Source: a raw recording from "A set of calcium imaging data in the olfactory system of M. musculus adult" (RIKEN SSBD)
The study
In vivo two-photon GCaMP imaging of the adult mouse olfactory system, from sensory neurons to mitral/tufted cells, comparing activity during nasal airflow and during odors at several dilutions. Narrow strips were scanned at about 28 Hz to follow single sniff cycles.

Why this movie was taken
It is one trial of a concentration series that also includes blank and 'Pna' (probably phenethylamine) trials. A tracheotomized mouse receives artificial sniffing, one cycle per 0.6 s (inferred). GCaMP3 reports calcium in mitral/tufted cells of the olfactory bulb, probably their dendrites in glomeruli (inferred). The odor is octylamine 1:100, read from the file label; onset at about 55 s is inferred, not recorded, and no odor end time or breathing trace is given. Both panels show the same 509 x 24 µm strip, 0.66 µm per pixel. Top: gray fluorescence, lightly smoothed. Bottom: dF/F against the mean of 48-53 s, 4 µm blur; black no change, red +30%, yellow +80%, white +150% or more, blue -25%, cyan -50%. There are 207 frames, 0.106 s apart, each the mean of 3 scans, covering 48.0-69.8 s of a 73 s recording. Motion and bleaching are uncorrected; detector offset is not subtracted.

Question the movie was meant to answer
Does fluorescence in the strip change around the inferred odor period or with the sniff cycle, and if so where, when and in which direction?

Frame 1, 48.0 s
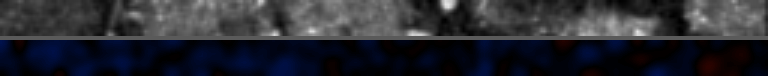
Mitral and tufted cells carry the olfactory bulb's output. Each sends an apical dendrite into a glomerulus, where it meets axons of sensory neurons that share one odorant receptor. Odor-driven axons release glutamate, the dendrites depolarize and calcium enters, brightening GCaMP3; periglomerular and other interneurons restrain that drive. In other work, airflow alone can activate mechanosensitive sensory neurons, so artificial sniffing may impose a 0.6 s rhythm even without odor. The experiment asks how octylamine, an amine, alters activity in this strip: excitation should raise calcium, while lateral inhibition could lower it below the sniff-driven baseline.

GCaMP3 fills several finely textured patches, probably dendritic tufts of neighboring glomeruli, separated by dim gaps that may hold unlabelled cell bodies or vessels. The compact bright spots could be somata or thick dendrites cut in cross-section.

The network is at its pre-odor baseline, about 7 s before the inferred onset. Calcium lies near the reference mean, slightly below it across much of the strip and slightly above it in part of the tuft at one end. That mild, patchy imbalance could reflect sniff phase, spontaneous activity or noise; one frame cannot separate them. No glomerulus shows a strong response.

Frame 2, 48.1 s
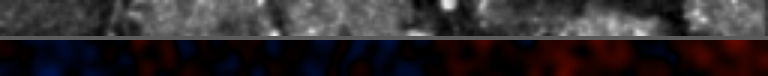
Calcium edges upward in the dendritic tufts toward one end of the strip, while tufts toward the other end stay near or just below the reference mean. The end tuft and its bright neighbor now sit weakly above baseline, well under the +30% level, and the earlier dip elsewhere has become patchier. No odor is expected yet, so if this rise is neural, it probably reflects sniff-locked or spontaneous input: each inhalation could drive sensory axons, and GCaMP3 can begin to brighten within about a tenth of a second.

Glomeruli differ in how strongly and when they follow airflow in other work, which could explain an uneven rise. Averaged over either whole tuft the step is about 4%, two to three times the random scatter, so noise alone is an unlikely cause, though small patches within a tuft remain noisy and slight axial movement could also brighten them. A sniff-driven source predicts that the same tufts will rise again about every 0.6 s.

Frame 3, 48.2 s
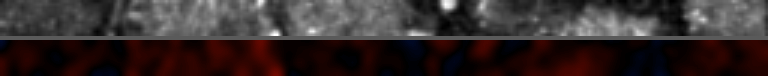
Calcium now rises weakly in tufts along most of the strip, including those that sat near or below the reference mean a tenth of a second ago. The end tuft, which rose first, has already slipped back a little, while its bright neighbor stays slightly raised. All of this remains below about +30%.

A shared inhalation could do this: airflow reaches many sensory neurons at once, and their glomeruli then depolarize with slightly different delays. The dim gaps around the isolated bright spot and before the end tuft stay near or below baseline, which favors a signal in the tufts over a uniform brightness change, though noise is high in such dim tissue.

The strongest increase borders a bright spot at the edge of one tuft, where a small tissue shift could mimic calcium. One broad rise is not yet a rhythm; a sniff-driven source predicts a decline and another rise near 48.8 s.

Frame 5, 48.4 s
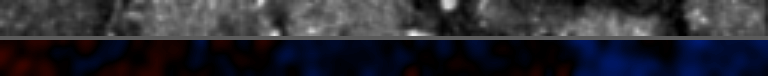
Calcium in the mitral/tufted tufts falls back, completing the decline that a sniff-driven rise predicted. The end tuft and its bright neighbor, among the first to brighten, now drop furthest, to about 5-6% below the reference mean. The middle tuft had already lost its rise by 48.3 s, while tufts at the opposite end stayed raised until then and are only now fading to a patchy mix around baseline. This staggered order fits glomeruli that share one inhalation but differ in phase, although one cycle cannot establish it.

The dip need not mean inhibition: the reference averages several sniffs, so each trough should fall below it. Interneurons could still sharpen the decline. GCaMP3 blunts so fast a swing but need not erase it, since breathing-locked GCaMP3 signals are recorded from bulb glomeruli in other work (PMC4429559). Axial tissue movement remains plausible, especially as part of the dim gap beside the end tuft darkens too. Recovery in the end tufts near 48.7-48.8 s would support the rhythm.

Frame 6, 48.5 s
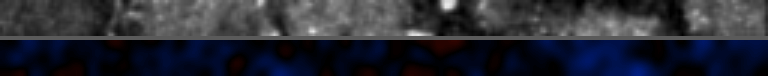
The low-calcium phase now extends to the tufts at the opposite end of the strip, which were the last to stay raised and have slipped just below the reference mean within about a tenth of a second. The end tuft is already patchier and closer to baseline, while its bright neighbor remains the lowest. So the tufts that fell first may also be recovering first, as expected if one inhalation drives glomeruli with different delays and sensory input lapses between sniffs.

Landmarks between the tufts hold their positions, so a sideways tissue shift is an unlikely cause; axial movement remains possible. The isolated bright spot is slightly raised and the dim tissue around it stays near baseline, which argues against a uniform loss of light, though noise is large there. The dip is shallow and still needs no active inhibition. A renewed rise, starting in the end tufts within about 0.2-0.3 s, remains the test.

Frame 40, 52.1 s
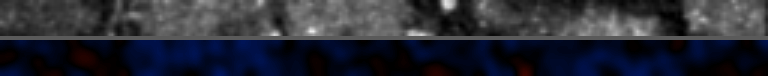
The tufts have repeated the staggered rise and fall seen at the start, which strengthens the case for sniff-locked drive, while their resting calcium has not visibly changed. In the cycle ending now, the end tuft and its bright neighbor rise first, at about 51.6-51.7 s. The middle tufts and then the opposite end follow by 51.8 s. The first pair falls by 51.9 s, while the opposite end stays raised until 52.0 s. Now nearly the whole strip is slightly below the reference mean, as at 48.5 s, about six 0.6 s cycles earlier.

Each inhalation probably excites sensory neurons whose glomeruli differ in delay, perhaps through receptor sensitivity, airflow timing or interneuron inhibition. The dim gap around the isolated spot changes less than the tufts, and landmarks hold position, but rhythmic axial movement could still contribute. All swings stay under +30%, giving a pre-odor rhythm against which octylamine can be judged.

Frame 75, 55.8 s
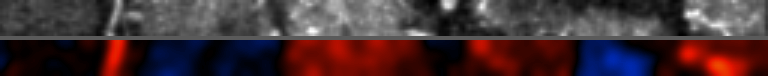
Octylamine has probably reached the nose: glomeruli that shared a weak sniff rhythm now diverge, some excited and others suppressed. The first departure comes at about 55.2 s, matching the inferred onset, in the tuft between the isolated bright spot and the bright neighbor.

That tuft reaches about +20% on average by 55.3-55.4 s, locally well above +30%, then sags to about +10% by 55.7-55.8 s as the middle tuft rises to about +15%. Different receptor affinities could stagger glomeruli this way, but one cycle cannot separate sniff phase from growing recruitment. A thin process crossing the gap near the opposite end brightens from 55.3 s to about +27%, and one at the end tuft's edge stays bright; both are probably mitral/tufted dendrites.

The bright neighbor sinks from 55.6 s to about -10%, below its earlier troughs, while the end tuft rises, so the two no longer move together. Interneuron inhibition, or reduced sensory drive, could explain this. Axial movement alone would not readily give such sharply bounded, opposite changes. A no-odor trial from this series lacks these early rises and this suppression, which favors an odor response over the airflow rhythm.

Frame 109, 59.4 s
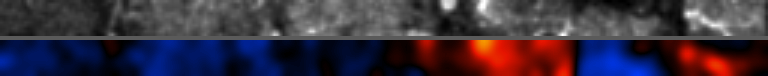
The odor response has narrowed: one glomerulus stays strongly excited while most of its neighbors are quiet or suppressed. The middle tuft followed four or five sniffs after onset, each peak weaker than the last from about +15%, and now sits at or slightly below baseline throughout a whole sniff cycle. The thin process near the opposite end has also lost its calcium rise, and the tufts there are about 7-9% below reference. Sensory adaptation or delayed interneuron inhibition could produce this. The widespread drop develops mainly over 57-59 s, too unevenly for bleaching alone; axial drift could contribute.

The tuft between the isolated spot and the bright neighbor was strongest at 56-58 s and remains raised, weakening around 59.2-59.3 s and recovering by 59.4 s, as each inhalation probably renews strong input. A small structure beside the isolated spot joined late, from about 56.4 s, and is fading slowly; it may be a dendrite or juxtaglomerular cell. The end tuft's elevation is now mostly confined to its bright process, which follows a similar rhythm.

The bright neighbor stays 13-16% down on average, about 20% at its core, and its sniff rhythm is nearly abolished, so its airflow drive no longer gets through. Lost sensory input is a strong alternative to lateral inhibition: in other work, suppressed mitral/tufted calcium nearly always came with reduced glutamate input (PMC8059884).

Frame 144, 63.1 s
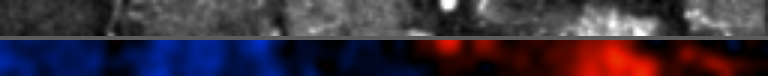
The bright neighbor glomerulus has reversed from suppression to excitation. Its calcium stayed about 15% low until 61.1 s, recovered partly at 61.2-61.5 s, dipped again, then jumped from about -10% at 61.6 s to +24% by 61.9 s. Sniff-locked peaks followed at 62.5 and 63.1 s, with troughs above baseline, so the suppression was reversible and renewed airflow drive probably rides on a sustained rise.

The adjacent tuft, which had been weakening, surged at 61.4-62.0 s and peaked together with the neighbor at 61.9 s. Only afterward did it fall, to a weak rise by 62.8 s, so the neighbor was not released by that tuft falling silent. The opposite-end tuft beside the middle tuft also recovered briefly, at 61.3-61.5 s. Such abrupt, shared timing suggests that the odor ended or fell at about 61.1 s, six seconds after onset, although its end is unrecorded. Release from inhibition, restored sensory drive or rebound could then produce the excitation.

The isolated spot, perhaps a soma, rises from about 61.3 s and follows the rhythm, as does the end tuft's process. The middle and opposite-end tufts remain mildly low, so lingering inhibition there cannot be separated from bleaching or axial drift, neither of which readily explains the bounded reversal.

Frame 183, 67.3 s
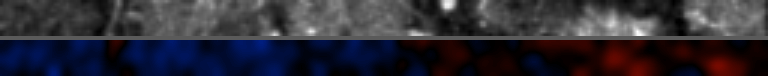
The bright neighbor glomerulus has gradually lost its late excitation and returned to a weak sniff rhythm around its pre-odor level. Its sniff peaks decline from about +24% at 63.1 s to +14% near 65 s and +8% at 66.7 s; it then dips to about -6% at 67.1 s and rises again by 67.3 s. Its troughs had already reached baseline by 63.6-64.2 s. A transient rebound after odor offset, or a fading late odor response, could explain this. Airflow-driven input probably continues through it. The adjacent tuft has settled near baseline; the isolated spot still pulses, reaching about +15% at 66.7 s before falling back.

Recovery is incomplete elsewhere. The brightest part of the end tuft's process stays raised throughout the cycle, suggesting local calcium that outlasts the glomerular response. The opposite-end tufts remain mildly low, and the middle tuft slightly low. A no-odor trial from this series develops a similar late deficit at the opposite end, so bleaching, drift or slow network change is likelier there than lasting odor-driven inhibition. The thin process near the opposite end has climbed slowly from about -4% to just above its reference; its frame-to-frame swings are too small to assign a sniff phase.

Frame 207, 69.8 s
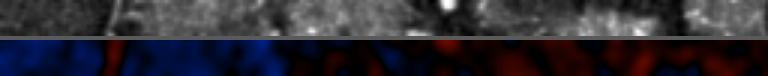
The circuit has largely returned to its weak sniff rhythm. The bright neighbor glomerulus dips slightly below the reference mean at 69.4-69.5 s, rises within about 0.1 s, peaks near 69.7 s and is fading by 69.8 s. That peak comes about four 0.6 s cycles after the 67.3 s rise, and the tuft beside it follows weakly, so airflow probably still drives both without a sustained odor response.

The middle tuft has recovered from its mild deficit to around baseline throughout the cycle. Bleaching alone would not reverse, so fading inhibition or a focus shift is likelier there. The opposite-end tufts stay low, where bleaching remains possible.

The thin process near them is now raised throughout the cycle, by about 4-13%. It could carry slow dendritic calcium, but it also stands out more clearly than at 67.3 s, as a small axial shift could produce. The end tuft's process remains elevated, weakening by 69.8 s.

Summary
Mitral and tufted cell dendrites receive glutamate from sensory axons in glomeruli, while interneurons restrain this excitation. Before odor, the tufts rose and fell by a few percent every 0.60 s, the end tuft and bright neighbor leading the opposite end by about 0.1 s, probably because airflow drives sensory neurons on each sniff.

At about 55.2-55.3 s, probably when octylamine arrived, the tuft between the isolated bright spot and the bright neighbor was excited within one or two frames. After a brief lull near 55.8 s it was strongest at about 56-58 s (tuft average about +28%; 35-45% in its most active part). The response weakened gradually, with sniff-locked dips, surged again at about 61.4-62.0 s and fell to near baseline by about 62.8 s. The middle tuft followed only four or five sniffs, and the bright neighbor was held about 15% down (core about 20%), its rhythm nearly abolished, from 56 to 61.1 s.

The bright neighbor began to recover at 61.2 s and was excited by 61.9 s, in the same frame as the first tuft's last peak; its excitation then decayed over several seconds. By 67.3-69.8 s most activity was near baseline, but the opposite-end tufts stayed low.

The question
Largely answered. Fluorescence clearly changes around the inferred odor period, in both directions. The tuft beside the isolated spot rises from 55.2 s to about 62.8 s; the middle tuft rises from 55.7 to about 58.3 s; the bright neighbor falls from 55.6 to 61.1 s, then rises from 61.8 s. Abrupt shared changes near 61.2 s suggest odor offset about 6 s after onset.

Sniff-cycle changes are also clear once whole tufts are averaged: before odor, a 0.60 s rhythm of about 2-6% explains roughly 60-90% of the short-term variation in each tuft. A blank trial shows the same period and order, so the rhythm needs no odor. With no breathing trace, its phase relative to inhalation is unknown.

The blank lacks the neighbor's suppression and the strong responses of the tuft beside the spot and the thin process, so these are probably odor responses; phenethylamine-labelled trials also suppress the neighbor. But the blank is not silent: one opposite-end tuft rises by about 20% at 56.2-62.5 s, so valve, airflow or residual odor effects exist. The late opposite-end deficit also occurs in the blank and is not octylamine-specific.

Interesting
1. The bright neighbor switches from suppression to excitation while the adjacent tuft is still surging, so release by that tuft falling silent is not the cause. The same switch follows suppression in phenethylamine-labelled trials. It could be rebound from inhibition or restored sensory drive; in other work suppressed mitral/tufted calcium nearly always tracked reduced glutamate input (PMC8059884). The reversal is certain; its cause is not. Glutamate or sensory-axon imaging in this glomerulus, with recorded valve timing and local GABA receptor block, would separate these.

2. The strongly driven tuft declines slowly, then surges at about 61.4-62.0 s before shutting off. An off response, waning inhibition or a change in odor delivery could do this. The surge fills the whole tuft, but I cannot say whether it repeats with octylamine. Repeated trials with a photoionization detector at the nose would test it.

3. The end tuft's process stays raised at 67.3-69.8 s, after nearby responses fade, and the thin process near the opposite end is raised again late; neither is raised late in the blank. Individual dendrites may hold calcium longer than their glomeruli, but focus shift is a serious alternative, especially for the thin process. Volumetric imaging with a calcium-insensitive second fluorophore would decide.

